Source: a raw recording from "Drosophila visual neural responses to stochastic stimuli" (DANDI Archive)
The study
The authors alter ion channel expression in single cell types of the motion-detection circuit of living Drosophila and ask how input timing sets the speed tuning of motion detection. The direction-selective cells are T4 (light edges) and T5 (dark edges); T4 receives excitation from Mi1 and Tm3 and inhibition from Mi4 and CT1.

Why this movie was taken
It is one of many recordings from flies with manipulated cell types and genetic controls. This female overexpresses the potassium channel slowpoke in Mi1; the imaged cells are T4 and T5 in the optic lobe, with GCaMP6f (brighter when calcium rises). Two-photon, 930 nm. Left: fluorescence, fixed contrast. Right: dF/F against each pixel's 25th percentile in this clip, from -32.8% (black) to +457.3% (white). The clip covers 0 to 59.69 s, 195 frames, each averaging 4 raw frames (about 0.31 s per frame, assuming 13 Hz; a series header says 3 Hz). It is the first 780 of 12762 raw frames, not chosen for its content. The session included sine-wave gratings, but the stimulus during this clip is not stored. Stripes or uniform flicker are probably stray stimulus light. The stored frames appear already motion-corrected, so black margins and jumps can occur. Scale not recorded; the picture may be rotated or mirrored.

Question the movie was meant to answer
Does T4/T5 calcium change during this part of the session, and if so where and when?

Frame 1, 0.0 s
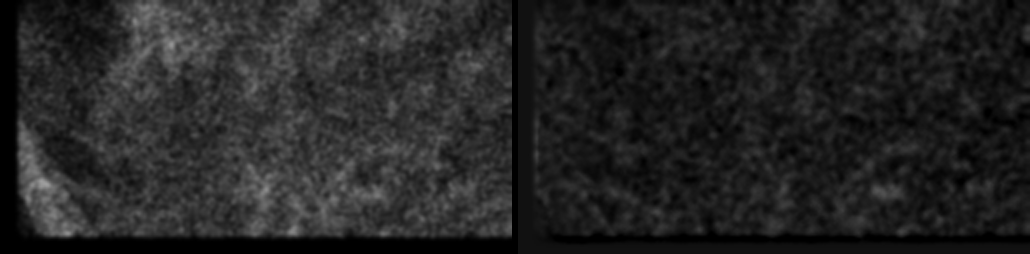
T4 and T5 cells are the fly's first strongly direction-selective neurons: T4 responds to moving light edges and T5 to dark ones. T4 dendrites lie in the medulla and T5 dendrites in the lobula, and both send axons to the lobula plate, where four layers each carry one preferred direction. A T4 cell compares neighbouring points in space through inputs with different timing, so motion in its preferred direction brings excitation from Mi1 and Tm3 together effectively, while Mi4 and CT1 inhibition suppresses the opposite direction. Here Mi1 carries extra slowpoke, a calcium-activated potassium channel that should help repolarise it. This may reshape the timing of Mi1's drive to T4 and so T4's speed tuning; T5, fed by other cells, should be less directly affected.

At the start, T4/T5 calcium is close to resting. GCaMP6f gives a diffuse, grainy glow through a broad neuropil, probably lobula plate terminals, and a brighter wedge across a dark gap may be a neighbouring neuropil holding T4/T5 processes. dF/F is low almost everywhere, with only one small, faintly raised patch in the broad neuropil, which could be a weakly active terminal or noise. The close-up shows no coherent response, and one frame cannot reveal direction selectivity or a slowpoke effect.

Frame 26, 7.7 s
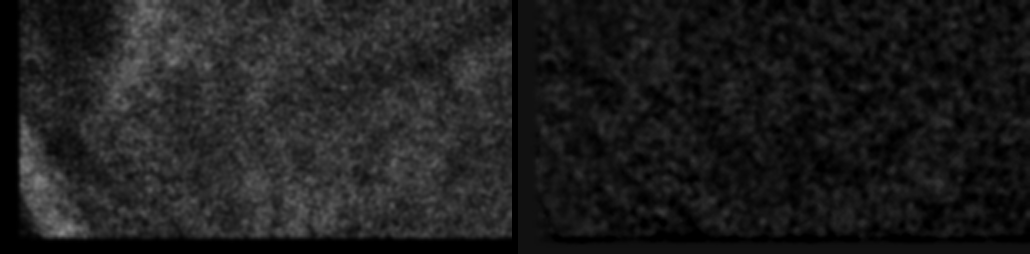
T4 and T5 stay near resting calcium through these first 8 s, with no terminal or layer showing a sustained rise. The faint patch noted at the start has largely gone by 0.9 to 1.2 s and does not return. GCaMP6f decays within about a second, so a brief event in a few terminals would fit, but so would noise. The brighter neuropil bordering the gap and the wedge across it keep their fluorescence without a matching dF/F rise, so they probably hold more labelled processes or indicator rather than more active cells.

In other recordings, T4/T5 respond weakly to static scenes and need motion in their preferred direction to drive calcium strongly. This quiet probably means no effective motion reached these cells, though the stimulus is unknown, and it cannot be credited to slowpoke in Mi1. The whole field does rise briefly, to about 25% above baseline at 0.3 s, then falls to about 12% by 2 s and 2% by 7.7 s. Bleaching cannot produce the rise, so the early part is probably a small, widespread calcium response as the recording or stimulus begins, with some stray light; bleaching or falling calcium may share the slow tail.

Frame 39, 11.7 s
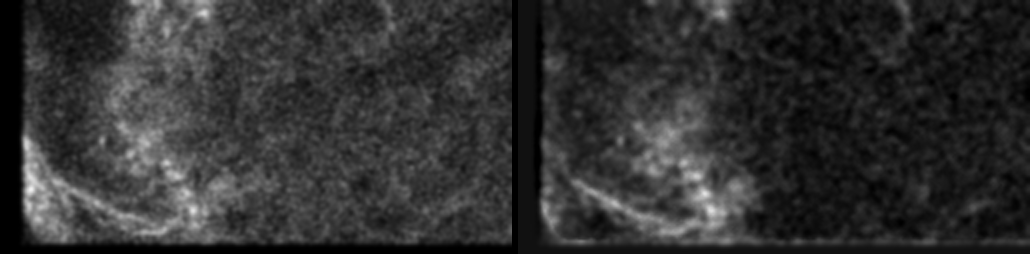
T4 and T5 leave rest in this interval, with calcium rising in different groups of processes in turn rather than across the whole population. A faint patch beside the gap appears at 8.9 s. At 9.2 s thin processes light up across the gap, joining the wedge to the neuropil border; they are probably T4/T5 neurites or axon bundles, which supports the wedge holding their processes. By 9.8 s separate patches have risen along the gap border and on the far side of the neuropil. A compact cluster between them is strongest at 10.5 to 11.1 s, while the border fades. From 11.4 s a larger, patchy response fills the border region, and a crossing process is bright again at 11.7 s.

Local, probably retinotopic or layer-specific, groups of terminals therefore seem to be driven by changing motion. Other flies, including genetic controls, also become active from about 9 s, so the drive is probably a visual stimulus early in the session rather than spontaneous activity. Signal also climbs slightly in the dark gap, as stray light from a brightening screen would do. A focus shift may sharpen the thin processes but would not easily explain patches peaking at different times.

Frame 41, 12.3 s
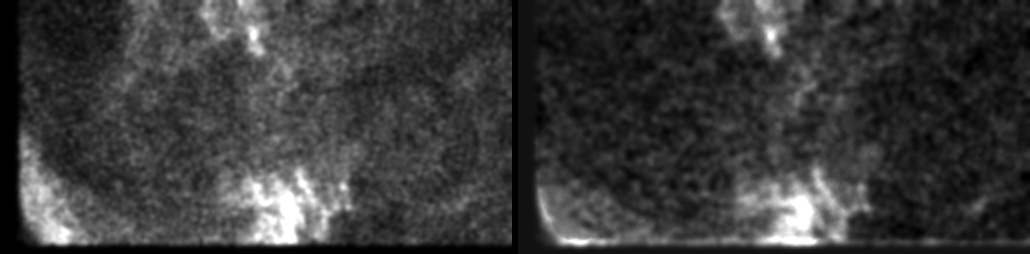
T4/T5 calcium now peaks more strongly and in a new place. By 12.0 s the patchy response along the gap border has largely faded, and a compact cluster has lit up deeper in the neuropil. By 12.3 s the brightest zone lies farther still from the wedge and breaks into finger-like processes, probably axon terminals or their branches. A second group across the neuropil brightens by 12.0 s and stays active in nearly the same place.

The wedge responds too: its signal climbs from about 90% above baseline at 11.7 s to 190% at 12.0 s and drops to 110% by 12.3 s. Its whole interior brightens while the tissue moves only slightly, so this is most likely calcium rather than a shifted plane. The wedge is probably the innermost medulla layer, which holds T4 dendrites (PMC7069908), though the lobula with its T5 dendrites is not excluded. The still-rising background suggests a brightening screen, which favours T4. The matching neuropil in other flies, controls included, brightens at about the same time, so a stimulus is the likely cause, and a pattern crossing the retinotopic map would recruit neighbouring terminals in turn like this. None of this isolates slowpoke in Mi1.

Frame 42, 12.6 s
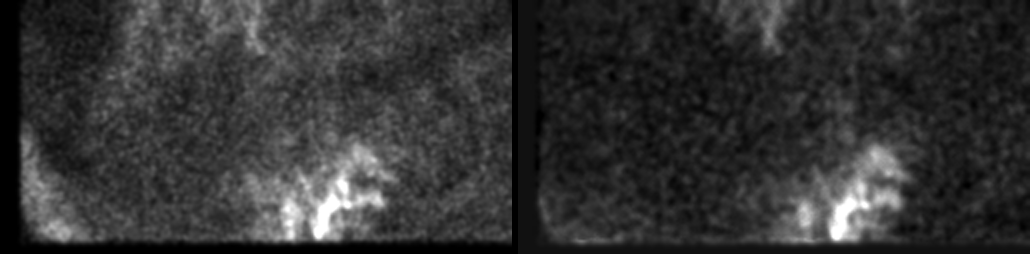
T4/T5 activity moves on again, with calcium rising in processes farther from the wedge as the group that peaked at 12.3 s falls. The former brightest cluster is reduced to a modest residual patch, and the finger-like process beside it persists as a faint streak in about the same place. Beyond them a thick process with several side branches lights up, probably a T4/T5 terminal arbor or a few overlapping ones. The group across the neuropil dims without moving.

Structures fading in place argue against a sideways tissue shift and for successive recruitment of neighbouring terminals, as a pattern crossing the retinotopic map would produce. A large drop within 0.3 s is quick but possible for this indicator: signal decay rates of 1 to 5 per second are reported for GCaMP6 sensors (PMC5138832). The wedge falls as well, from about 110% to 40% above baseline, so if it holds dendrites, their drive is ending while terminals farther along the map are still being recruited. The stimulus direction cannot be read here, so slowpoke's effect remains untested.

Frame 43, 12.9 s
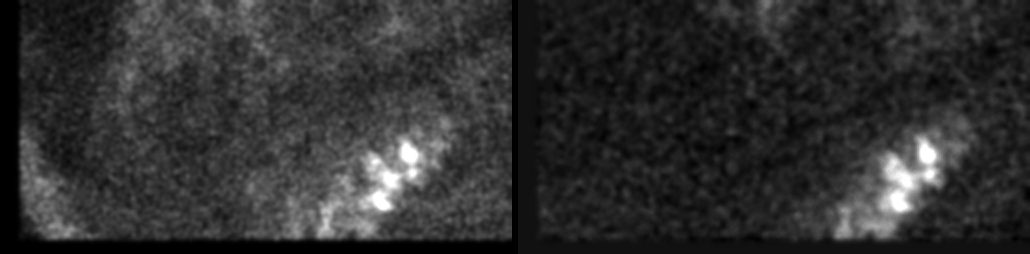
T4/T5 activity takes another step in the same direction, away from the wedge: calcium falls in the thick process that dominated at 12.6 s and rises in a row of compact swellings at and just beyond its side branches. These swellings are probably presynaptic boutons of neighbouring terminals. The stem persists dimly in about the same place while sites near the branch tips brighten, so the structure I called an arbor was more likely several overlapping cells than one.

Dimming in place beside new activation further supports successive recruitment of neighbouring terminals, as a pattern sweeping across their retinotopic map would produce. The group across the neuropil has dropped to about a third of its 12.0 s peak, so the whole population is not being driven together. Each group along the front is bright for only one or two frames, as expected if each terminal's drive ends abruptly once the pattern has passed and GCaMP6f then decays. Because the frame interval is itself assumed, the wave's speed cannot be read as a slowpoke effect.

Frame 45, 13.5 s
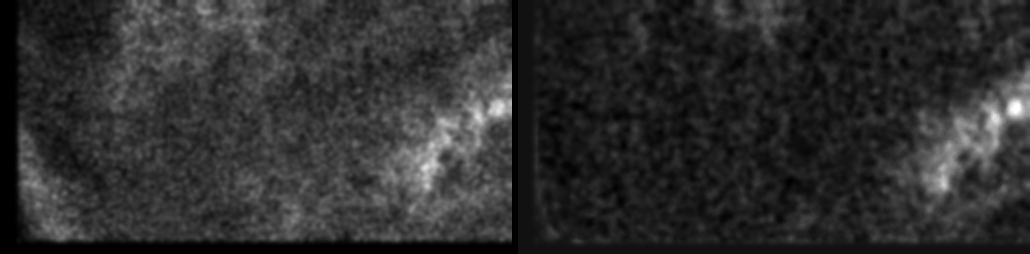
T4/T5 activity travels on away from the wedge and reaches the edge of the imaged field. By 13.2 s the boutons that peaked at 12.9 s have fallen to a diffuse haze, and a compact group just beyond them is bright. By 13.5 s that group has dimmed in turn to a mottled trail, leaving one bouton strongly active at the field edge. The trail probably reflects calcium clearance and GCaMP6f's slow decay. The wave may be leaving the field or weakening; the frames cannot separate these.

The recent groups line up along one strip, with quiet neuropil on both sides. This suggests terminals within a single lobula plate layer, and so one shared preferred direction, recruited in retinotopic order. The wedge and a faint branched process elsewhere stay nearly in place, which weakens a sideways shift as the cause, though depth changes remain possible. Layer identity, stimulus and any slowpoke effect are still unknown.

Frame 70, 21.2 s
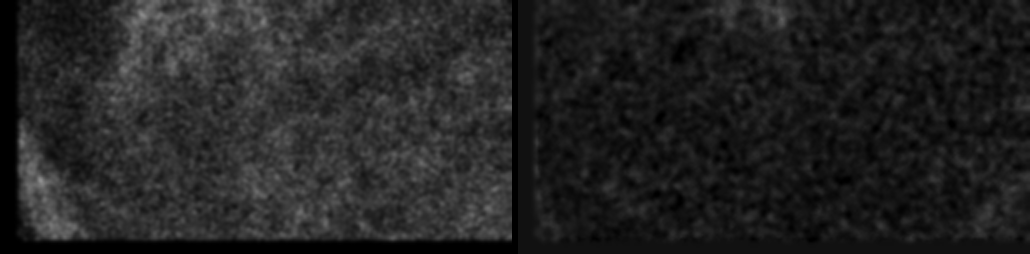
T4/T5 calcium returns almost to rest after the wave, and the terminals recover at different rates. The mottled trail along the strip has largely collapsed by 14.2 s, as expected once drive stops, calcium is cleared and GCaMP6f releases its calcium. The bouton at the field edge fades in place more slowly: still about 190% above baseline at 14.8 s, 90% at 17.2 s and near 50% by 18.8 s. That outlasts the usual GCaMP6f decay, so this terminal probably received some further input or cleared calcium more slowly.

Two other groups reactivate without any front. The cluster that peaked at 12.3 s brightens again briefly at 14.2 s, and the group across the neuropil stays raised to about 17 s, sinks by 18.8 s and flares once more at 19.1 to 19.4 s. Each keeps its place, so these are probably small local responses rather than tissue movement.

No second wave runs along the strip. The background stays slightly raised even in the dark gap, as if the screen remained bright but still. This quiet probably means effective motion stopped or left these cells' receptive fields, and says nothing yet about slowpoke.

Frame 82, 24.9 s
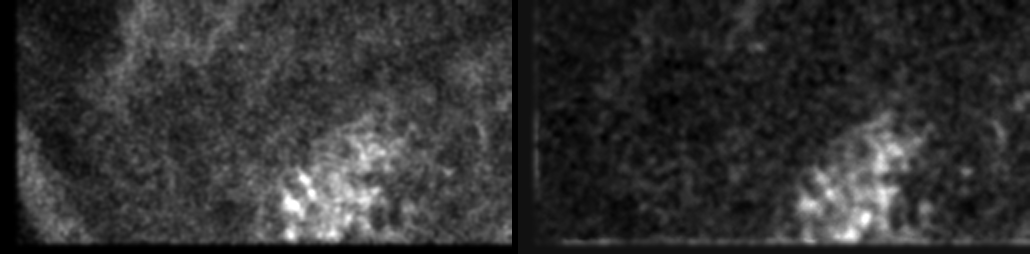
T4/T5 cells leave rest again, first weakly at the side far from the wedge, then strongly elsewhere. One small site there brightens at 21.5 to 21.8 s, and a thin branched neurite shows nearby to 23.1 s. At 23.4 s the compact cluster that was active at 12.3 and 14.2 s switches on, and by 23.7 s terminals along the gap border are active as well. The border response then advances: by 24.0 s it has moved deeper, at 24.3 s a haze lies between border and cluster, and by 24.9 s many more boutons beyond the cluster, away from the wedge, have joined.

This is a second sweep along much the same path as the first, and other flies, controls included, show one at this time, so a stimulus is likely. One thing differs: the wedge rises only to about 30% above baseline, against 190% in the first sweep. If the wedge holds T4 dendrites, this sweep is probably carried mainly by T5, the dark-edge cells. The background in the dark gap is now falling, which fits a dark edge crossing the screen. The cluster lights before the front arrives, so it probably has its own drive. Slowpoke's effect cannot be judged.

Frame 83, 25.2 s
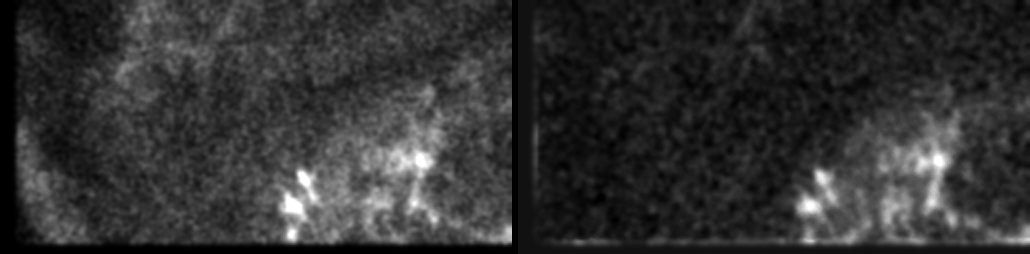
T4/T5 activity moves on away from the wedge, but this time one group behind the front stays active. Calcium falls to a haze across the middle of the patch that was bright at 24.9 s. Farther out, a compact swelling and the stalk joined to it brighten, probably a bouton on a T4/T5 terminal branch. The cluster nearest the wedge keeps its strong signal, with its boutons in almost the same places.

The advancing front again fits neighbouring terminals recruited in retinotopic order. The lasting cluster is not explained by GCaMP6f decay alone, since the terminals between it and the front dimmed within one frame. It may be receiving renewed drive, perhaps from a second bar of a grating, or may belong to another layer; both are guesses. The neuropil texture and the thin neurites elsewhere also change, so a shift in depth may sharpen the contrast, though stationary boutons argue against sideways movement. Slowpoke's effect remains unreadable.

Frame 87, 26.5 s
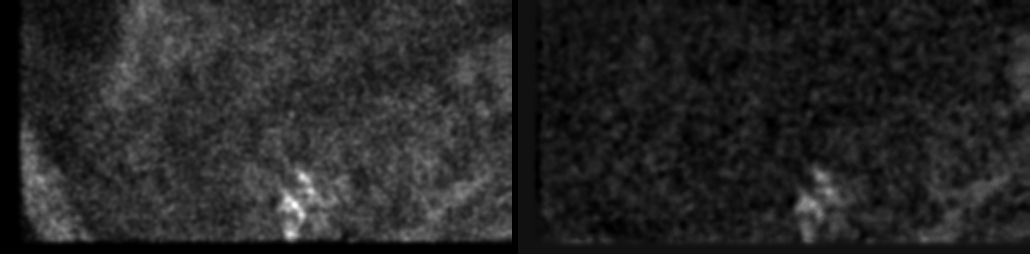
The second sweep of T4/T5 calcium runs out at the field edge, while one group of terminals behind it stays active. At 25.5 s the bouton and stalk at the front are dimmer but in place, and thin beaded branches beyond them light up, curving around a quiet area toward the edge. By 25.8 s these have collapsed to haze, with a weak rise farther out, and by 26.2 s little remains. This fits drive passing on to terminals outside the field.

The cluster nearest the wedge stays bright without advancing until 26.2 s, then weakens by 26.5 s. A moving grating bar should have recruited its neighbours, so my second-bar idea now looks less likely; sustained local input or slower calcium clearance is probable. The stationary cluster also argues against tissue movement as the main cause of the front's loss.

A faint oblique neurite at 26.2 to 26.5 s could be weak activity or a small depth change. Slowpoke's effect remains unreadable.

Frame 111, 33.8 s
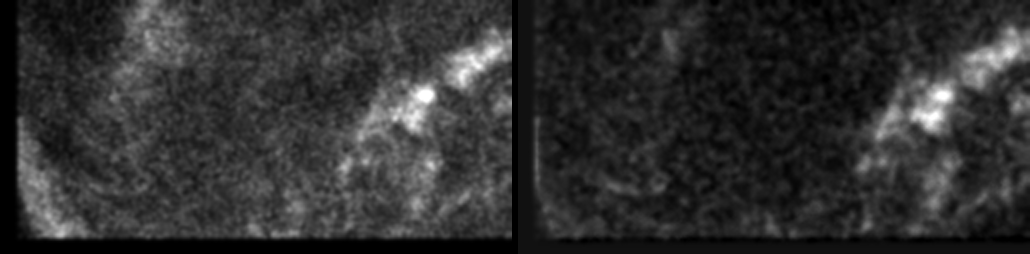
T4/T5 cells first settle back to rest, then a new group switches on strongly. The lingering cluster fades in place, weak at 27.7 s, hazy to 30.2 s and indistinct by 31.4 s, without recruiting neighbours. This tail is longer than GCaMP6f decay usually allows, so tapering input or slow calcium clearance remains likely.

After near silence, calcium jumps at the far field edge at 33.2 s. By 33.5 s the outer stretch of an oblique row is active, and by 33.8 s the front has moved along it toward the wedge side, lighting a row of swellings that are probably boutons of many neighbouring terminals in one layer. The row therefore fills in sequence, and in the direction opposite to the earlier sweeps. Weaker patches flank it, a thin neurite near the gap rises slightly, and the wedge begins to brighten, to about 40% above baseline.

Bouts now begin roughly 10 to 12 s apart, and other flies, genetic controls included, become active at nearly the same moments. That makes a shared stimulus sequence much likelier than a spontaneous rhythm. The background also starts to climb again, as a brightening screen would cause. Slowpoke's effect stays unreadable.

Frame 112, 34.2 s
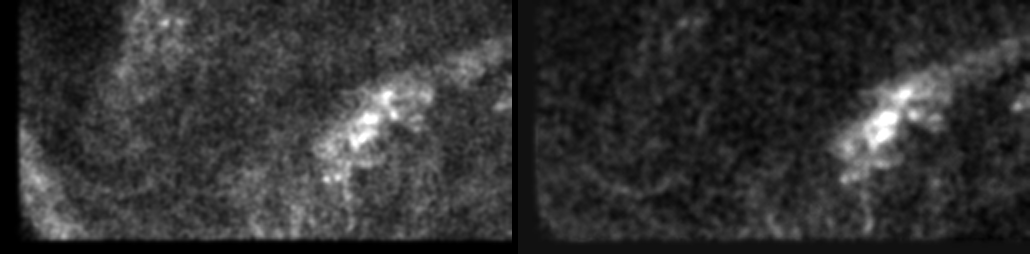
T4/T5 calcium moves farther along the oblique row within one frame, from the far field edge toward the wedge side. The outer stretch, strongly active at 33.8 s, falls to a faint band, and the brightest swellings there drop to a haze with a few boutons still raised. Terminals next to them, weak before, now form the brightest cluster, and the flanking patches have faded. The wedge stays in place while rising slowly to about 50% above baseline, so a tissue shift explains this poorly.

This continues the sequential recruitment begun at 33.2 s, roughly opposite in direction to the earlier sweeps away from the wedge. The row also lies beside the strip those sweeps used and overlaps it little. A reversed stimulus driving T4/T5 terminals in an adjacent lobula plate layer, with the opposite preferred direction, would produce both features, though the layers are not labelled. A thin process leading away from the cluster also lights up, probably an axon or neurite of an active cell, though a small depth change could expose it. Slowpoke's effect remains unreadable.

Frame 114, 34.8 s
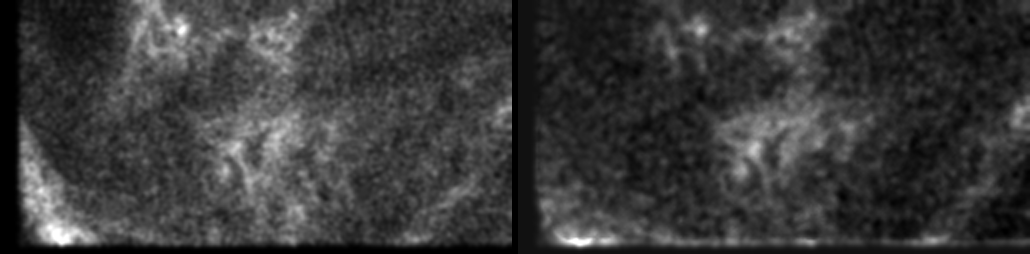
T4/T5 calcium keeps moving toward the wedge side but becomes weaker and more spread out. By 34.5 s the cluster that peaked at 34.2 s has fallen to one residual bright group, with a faint haze ahead of it. By 34.8 s that group is nearly gone, and the haze has become a patchy, branched response in mid-neuropil, probably overlapping terminals. This extends the sequential recruitment of the row. The lower peak may reflect weaker drive, or activity shared among more terminals or passing out of the focal plane.

Two further patches, one on the gap border and one across the neuropil from the cluster site, rise at 34.8 s, while a small site at the far field edge stays active. Such separate groups could be different stimulus positions or layers.

The wedge now brightens strongly, doubling from about 50% to 100% above baseline throughout its interior. The narrow rim at the image margin is movement, but the interior rise began before the margin shifted and is most likely calcium. Like the first sweep and unlike the second, this one therefore engages the wedge, which fits T4 and a light edge if the wedge holds T4 dendrites. Slowpoke's effect remains unreadable.

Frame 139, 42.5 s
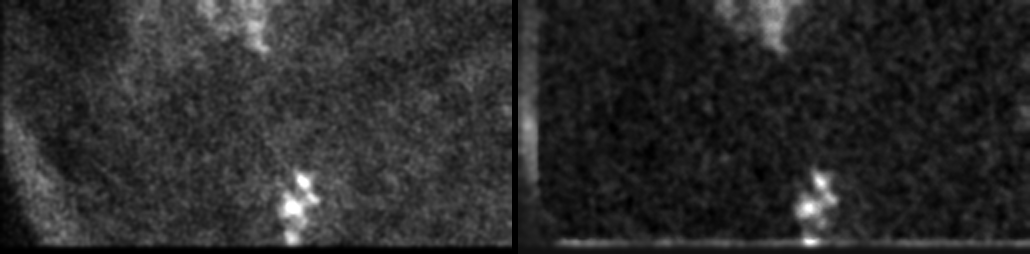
T4/T5 activity finishes its sweep and then changes to staying put. At 35.1 s the wedge and the group across the neuropil peak, at about 110% and 190% above baseline, and at 35.4 s the front reaches the gap border, where terminals flare to about 140% while thin neurites light up across the gap. All of this has faded by 36.0 s.

One compact group at the neuropil's edge, the same one that lingered after the second sweep, then starts a sustained rise: faint at 36.0 s, clearer at 37.2 s and strong from 38.8 s to the end of the interval, when it resolves into a few swellings, probably boutons of one or a few terminals. Its neighbours stay quiet. A rise over seconds followed by a long plateau needs continuing calcium entry, not just slow GCaMP6f decay; sustained local drive or intrinsic activity could supply it.

The cluster dips for single frames at 38.2 and 41.5 s, when the tissue jerks briefly. Right after each jerk the group across the neuropil and a bouton at the far field edge flare together and then decay over about a second with the tissue back in place. These flares are probably real calcium, perhaps linked to the fly's own movement. Slowpoke's effect remains unreadable.

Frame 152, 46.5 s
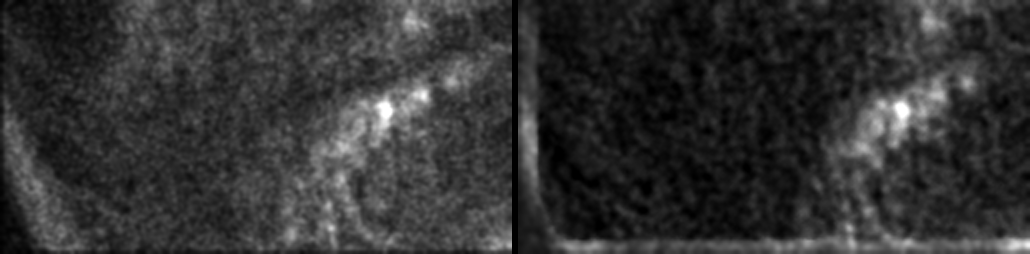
T4/T5 activity switches back from one persistent group to a fast sweep. The sustained cluster runs down from 42.5 to 44.3 s with its boutons in place, and the group across the neuropil fades with it. The cluster partly recovers at 44.9 to 45.2 s, so its input was probably fluctuating rather than simply ending. At 45.8 s calcium jumps in the oblique row at the far field edge. By 46.5 s that stretch has dimmed and terminals nearer the wedge side are brightest, with thin branches curving around a quiet area.

This repeats the row, direction and approximate speed of the sweep that began at 33.2 s, about 12.6 s after it, so the same stimulus direction has probably returned. The wedge, however, does not rise at all this time, just as in the second sweep. If it holds T4 dendrites, T5 and a dark edge are the likelier source, and the background has begun to fall. Genetic controls show the same alternation.

The sustained cluster almost vanishes as the front arrives. Inhibition by motion in its non-preferred direction is one guess, but slight tissue movement could also hide it. Slowpoke's effect remains unreadable.

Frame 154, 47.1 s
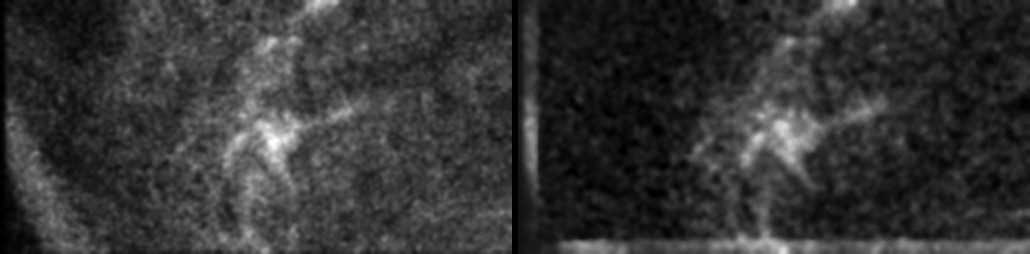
T4/T5 calcium continues its sweep toward the wedge side, and the response spreads into a branched pattern while losing little peak strength. By 46.8 s the stretch that led at 46.5 s has dimmed, and two compact swellings beyond it, probably boutons, are strongest. By 47.1 s these give way to a broader, branched group with a faint haze ahead of it, and fine neurites run from it toward the neuropil's edge.

The older part of the row fades in place to a thin trail, and the wedge is both steady and silent, so recruitment of neighbouring terminals explains this better than tissue movement.

The wider, branched response repeats the one at 34.8 s in nearly the same part of the neuropil, so it is probably stimulus-driven. A second site, across the neuropil from the row, was a single bouton at 46.5 s. By 47.1 s activity on that side has also shifted toward the wedge side and almost joins the main group. Two parallel fronts moving together could be one stimulus edge crossing two parts of the map or two layers. Without stimulus data, slowpoke's effect remains unreadable.

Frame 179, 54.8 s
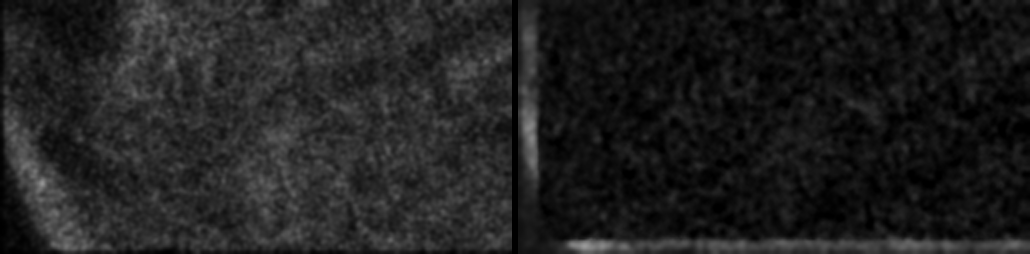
T4/T5 calcium completes its sweep at the gap border, then returns to rest. At 47.4 s the branched mid-neuropil response gives way to patches along the border, about 50% above baseline, and a thin process lights up beside the gap. At 47.7 s the border is strongest, near 70%, with fine neurites still visible, while the wedge beyond stays quiet. So this front, like the one that reached the border at 35.4 s, crossed the whole imaged map.

By 48.3 s only a faint, diffuse rise remains, and it sinks into noise by about 51 s. This fits drive ending, followed by calcium clearance and ordinary GCaMP6f decay; part of the slow fall is also seen in the dark gap and is probably stray screen light fading. No bouton lingers as after the earlier sweeps, which supports further input or slower local clearance as the cause of those long tails. The cluster active from 36 to 45 s does not return once the front has passed. Brief inhibition by motion alone therefore explains its loss less well; its input probably ended too.

The quiet that follows is present in other flies as well, so it is probably a pause in the stimulus. Slowpoke's effect remains unreadable.

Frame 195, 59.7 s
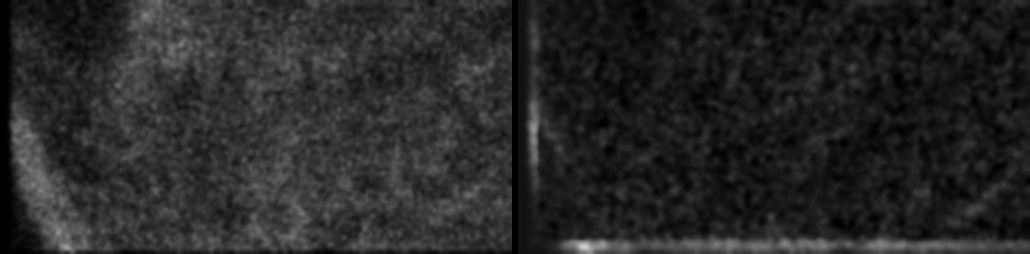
T4 and T5 stay near resting calcium until about 58.2 s, then a few thin processes brighten weakly and briefly. At 58.5 s fine neurites appear across the gap, and at 58.8 s they join a small looped, branched process at the neuropil border, probably T4/T5 axons or terminal branches. They weaken by 59.4 s and are lost by 59.7 s. A separate faint oblique process near the field edge far from the wedge, visible at 58.8 s, is still weakly raised.

The timing, about 12 to 13 s after the sweep that began at 45.8 s, fits another bout. Processes also crossed the gap at 9.2 s, about 2 s before the first strong sweep. Other flies, controls included, become active from about 57 to 58 s, and the dark gap brightens slightly here, so a new stimulus is probably starting. No bouton cluster lights up and no front advances before the clip ends, and the shifting image margin leaves a small depth change as a contributor.

The clip therefore shows local, recurring T4/T5 responses separated by quiet. Genetic controls show a similar sequence, but without the stimulus record and speed tuning it cannot show what slowpoke in Mi1 changes.

